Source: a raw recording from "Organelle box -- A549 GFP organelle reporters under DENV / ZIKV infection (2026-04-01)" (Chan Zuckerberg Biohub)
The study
Live A549 human lung adenocarcinoma cells, each well carrying one GFP-tagged organelle marker (SEC61B, TOMM20, EEA1 or CLTA), were imaged in 3D every 6 h on a spinning-disk confocal, in uninfected, Dengue-virus-infected and Zika-virus-infected wells.

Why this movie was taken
It is one field of many in a survey of organelles during infection, not chosen for what it shows. Well B3 received Dengue virus; the dose is not given. Left panel: GFP-tagged TOMM20, a marker of the mitochondrial outer membrane, as a maximum projection that may not span the whole cell depth (gamma 0.7, fixed contrast, brightest parts can saturate). Right panel: label-free phase of the same field, one plane. There are 4 frames, at 0, 6, 12 and 18 h after the first; filming began a few hours after virus was added. Scale 0.352 µm per pixel. No channel reports which cells are infected. Bleaching, drift and focus are uncorrected, and cells can move, divide or detach unseen between frames. The two uninfected movies listed with it have no GFP recorded.

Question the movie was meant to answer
Do the mitochondrial marker's distribution and brightness, and the cells' shape and number, change over 18 h in a Dengue-virus-treated well, and if so, how?

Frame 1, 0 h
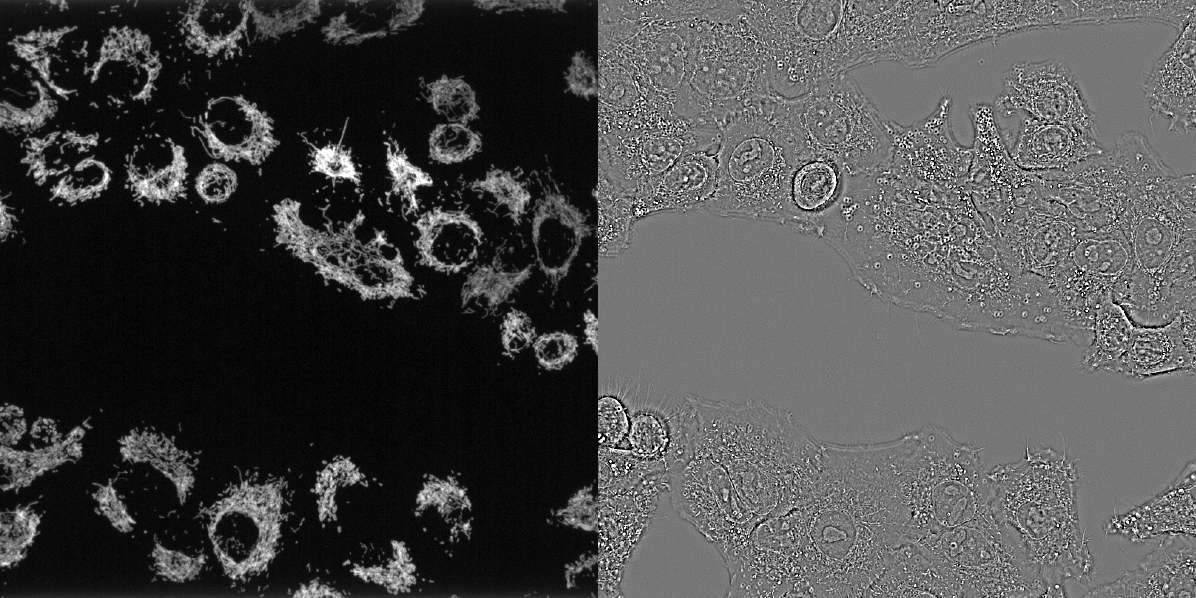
These A549 lung epithelial cells carry GFP on TOMM20, an outer-membrane receptor that helps import nuclear-encoded proteins, so the signal maps mitochondria rather than their respiratory activity. Mitochondria normally travel along microtubules and keep their shape by balancing fusion against fission. Dengue virus replicates on remodelled ER membranes; in other work, it has been reported to elongate mitochondria by suppressing DRP1-driven fission, or to break them up through mitofusin cleavage. The series asks whether anything like this develops here, although infection of individual cells is unknown.

A few hours after virus addition, most cells look well spread and attached, forming two sheets with broad lamellae bordering a cell-free gap. Their mitochondria are mostly threads and short rods, densely gathered around or to one side of the nucleus, with few reaching the thin cell margins. Two neighbouring cells hold theirs in compact, bright clusters, one sending out a long straight tubule, probably along a microtubule. Marker brightness already varies between cells, probably from differing expression, mitochondrial packing or cell thickness. A few cells are rounded, including a close pair bearing fine retraction fibres that may have recently divided. None of this variation can yet be assigned to dengue.

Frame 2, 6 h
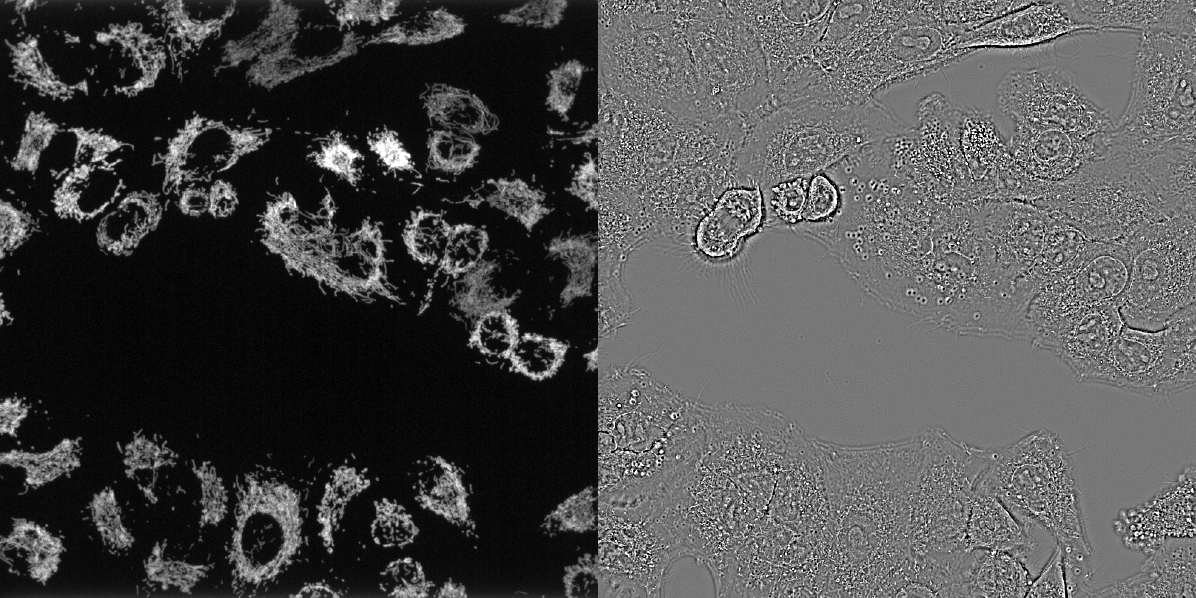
Cell division is continuing in this dengue-treated well, with no sign of widespread mitochondrial collapse. Where one rounded cell lay at the gap's edge, a tight pair of smaller rounded cells now sits, each with its own mitochondrial ring, most likely its daughters; one of the two already carries surface blebs. Blebs can form as cells leave mitosis, so they need not yet mean death. A neighbour has rounded up on retraction fibres and looks caught in the act: it is elongated and indented, with a pale, streaked zone between two darker masses, as in anaphase or early cytokinesis. Behind the gap edge, a cell that had one nucleus inside a broad mitochondrial ring has given way to two adjoining nuclei, each with its own ring, probably another division. The close pair across the gap has flattened, which supports the earlier guess of recent division.

Mitochondrial form is diverging between cells. In the large cell bordering the gap, and in a dimmer pair above, threads look longer and more separate, consistent with less fission, more fusion or simply flatter cells. Of the two brightest cells, one has drawn its network into a compact mass, its labelled area falling by about a third, from 230 to 155 µm². The other has lost its long tubule but keeps the same area. Both stay granular in phase, as they were at the start. Large round vesicles now stand out in the gap-edge cell. Dengue could contribute to these changes, but they also fit ordinary variation.

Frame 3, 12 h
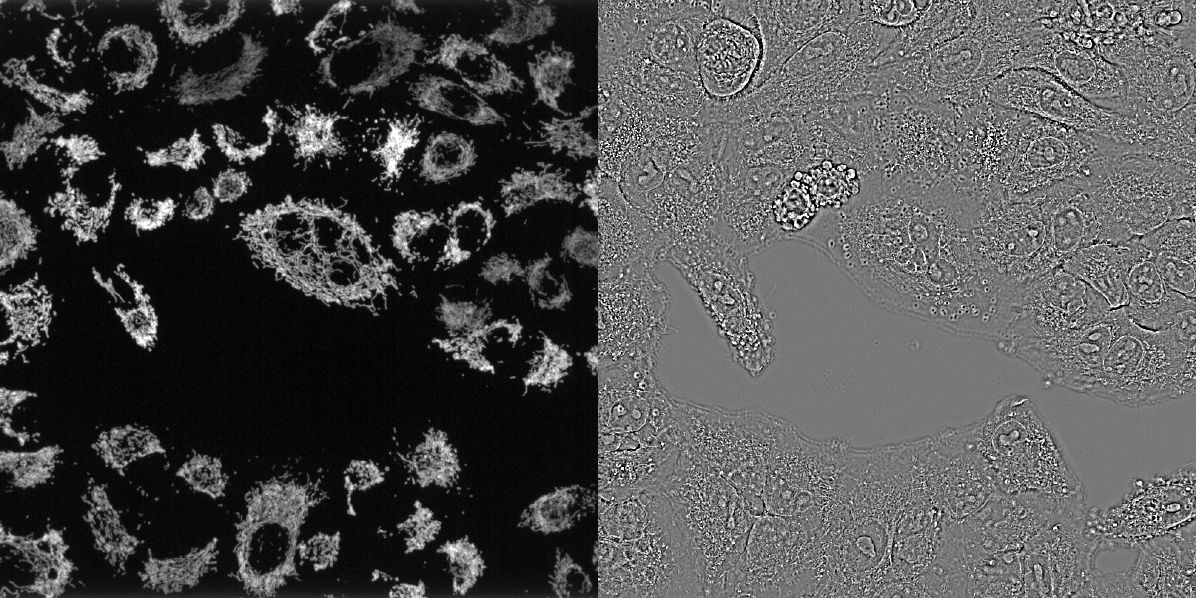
The two sheets are closing the gap between them: cells have filled its left end, a tongue of cytoplasm nearly bridges the right, and an elongated cell reaches into the open space. A smaller gap within the upper sheet has closed completely, so migration and spreading continue and cell-free area has fallen from about 21% to 13% of the field. Division continues too: a large cell in the upper sheet has rounded up, with rod-like bodies in place of a clear nucleus and mitochondria pushed to its rim, as expected early in mitosis.

The tight pair at the edge has not flattened, and blebs that marked one of the two at 6 h now cover both, though their mitochondria remain compact and labelled. If these were daughters, they failed to respread normally; apoptosis is possible, but without a death marker it is unproven. A cluster of blebs has also appeared at the field's upper border.

The two brightest cells have spread their mitochondria outward into radiating rods and short threads. In the one that had compacted, labelled area has returned to about its starting value, so that compaction was reversible. The large gap-edge cell now surrounds several nucleus-like spaces with a long, branched network, suggesting multinucleation and a fusion-favoured state. Several cells to its left instead carry shorter, thicker rods, consistent with more fission or stress. Such opposite states side by side do not reveal a uniform dengue effect; infection could differ between cells, as could cell cycle and spreading.

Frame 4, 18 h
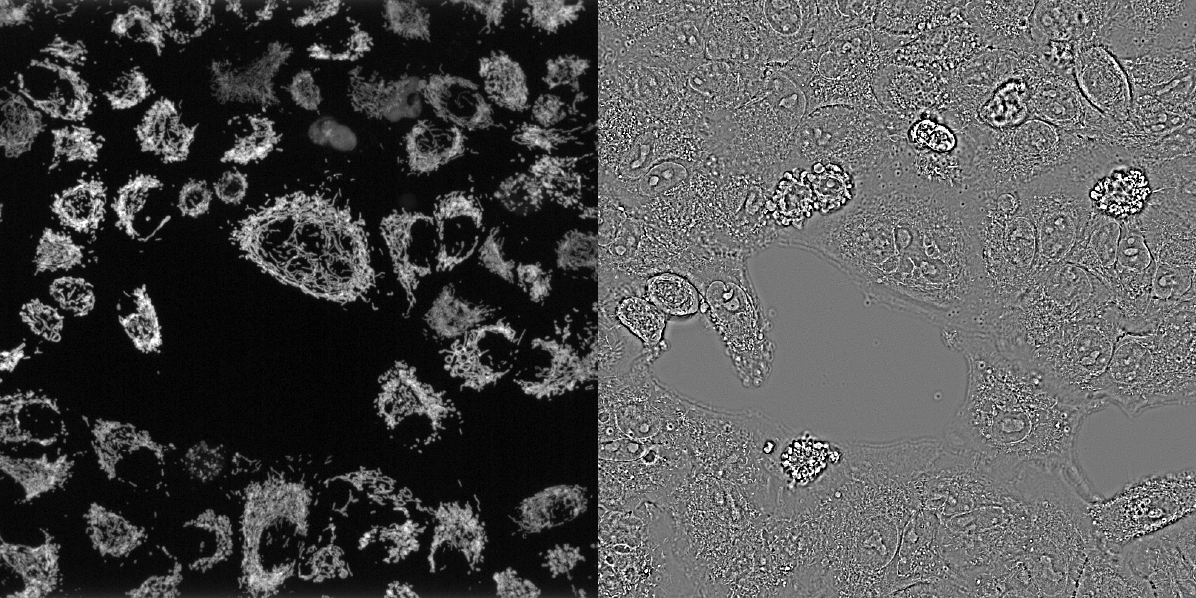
Cell loss now appears alongside continued growth, and the two brightest cells are among the missing. Neither of their intense mitochondrial clusters remains. Two compact, refractile bodies with smooth, diffuse signal and no clear mitochondrial threads lie nearby, one about 6 µm and the other about 16 µm from where those cells were centred at 12 h. The nearer body is probably the remains of one of them, and the second may be the other, as expected if dying cells lost organelle structure, though autofluorescence could contribute and the deaths fell between frames. If so, their outward spread at 12 h was not a lasting recovery. Two more cells are covered in blebs, one in each sheet, and their TOMM20 signal is dim and punctate. The older blebbed pair keeps distinct mitochondrial rings after at least 6 h of blebbing in both cells, so the apoptosis suggested earlier is slow, stalled or not the explanation.

At the gap's left end, where one spread cell sat, two adjoining rounded cells with smooth outlines and clear mitochondrial threads are probably its daughters. A cell from the lower sheet has advanced into the narrowing and the sheets have joined on the right, splitting the gap. The multinucleated-looking cell retains its long network, and most cells remain spread with varied threads and rods. Dengue may explain the deaths, but uninfected wells filmed in phase also contain blebbed cells and a shrunken, refractile one, so dying cells alone do not mark infection.

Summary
A549 cells continually reshape their mitochondria by fusion, fission and transport along microtubules, while spreading, migrating and dividing. TOMM20-GFP reports where the outer membrane lies, not respiration.

At 0 h most cells were spread in two sheets, with perinuclear threads and short rods. By 6 h a rounded cell at the gap's edge had been replaced by a probable daughter pair, one already blebbed; a neighbour was apparently in anaphase, and a cell behind the edge had probably divided. One of the two brightest cells had compacted its mitochondria, and by 12 h both had spread them outward; by 18 h both were gone. The large gap-edge cell, apparently multinucleated, showed a long, branched network at 12 and 18 h, while nearby cells carried shorter rods.

The sheets advanced, closing a smaller upper gap by 12 h and joining across the main gap on the right by 18 h; cell-free area fell from about 29% to 10% of the field. Both cells of the edge pair were blebbed from 12 h. At 18 h two more cells were blebbed with dim, punctate marker, and two refractile bodies had smooth signal without threads, probably dead or dying cells and possibly the remains of the two brightest. Another probable daughter pair had appeared.

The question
This movie answers the question partly. Mitochondrial distribution changed in individual cells, with compaction in one at 6 h, spreading at 12 h, and long networks beside short rods at 12 and 18 h, but there was no uniform elongation, fragmentation or collapse. Marker brightness varied between cells throughout. The typical brightness of labelled mitochondria stayed within about 3% over 18 h on the displayed scale, and two other dengue fields also changed little; loss of the two brightest cells removed most of the saturated signal, and dimming accompanied blebbing at 18 h. Bleaching and focus are uncorrected. The field became more crowded, through probable division, spreading and possibly immigration, while blebbing began in one cell at 6 h and reached several by 18 h.

Two uninfected movies, which appear to show overlapping parts of one area, lack TOMM20 but can be compared in phase. Their cells also divided and closed gaps, from about 27% to 5% cell-free, and they too included a blebbed pair and a shrunken, refractile cell. Division, gap closure and occasional blebbing therefore need no virus. More dead or blebbed cells are visible at 18 h in this dengue field, but the samples are too few to assign that to dengue. Its effect on mitochondria remains unanswered, since infection is unmarked and no uninfected TOMM20 signal was recorded. In other A549 work, dengue impaired mitochondrial fusion by 24 h after infection [PMC4696832], so a later effect could be missed.

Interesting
1. The edge pair stayed rounded from 6 to 18 h, blebbed first in one cell and then in both, yet kept distinct mitochondrial rings, unlike the other blebbed cells. Failed respreading after mitosis, or slow or stalled death, could explain this. I am confident of the persistence, but only moderately of the shared parentage. Imaging every few minutes with a histone reporter, caspase-3/7 dye and a viral antigen stain would test it.

2. The large cell combines several nucleus-like spaces with a long network, perhaps after failed cytokinesis or cell fusion. Multinucleation is likely; a causal link to mitochondrial length is speculative. DNA and membrane stains, plus network measurements in multinucleated cells with and without virus, would help.

3. The two brightest cells spread their mitochondria outward at 12 h, one after compacting, and had vanished by 18 h, with refractile bodies left nearby. High marker expression, stress or infection could each have preceded death. I am sure of the disappearance of their signal, fairly confident that at least one died, and unsure of the cause. Faster 3D imaging with a death dye and a viral reporter, across expression levels and in uninfected cells, could separate these.

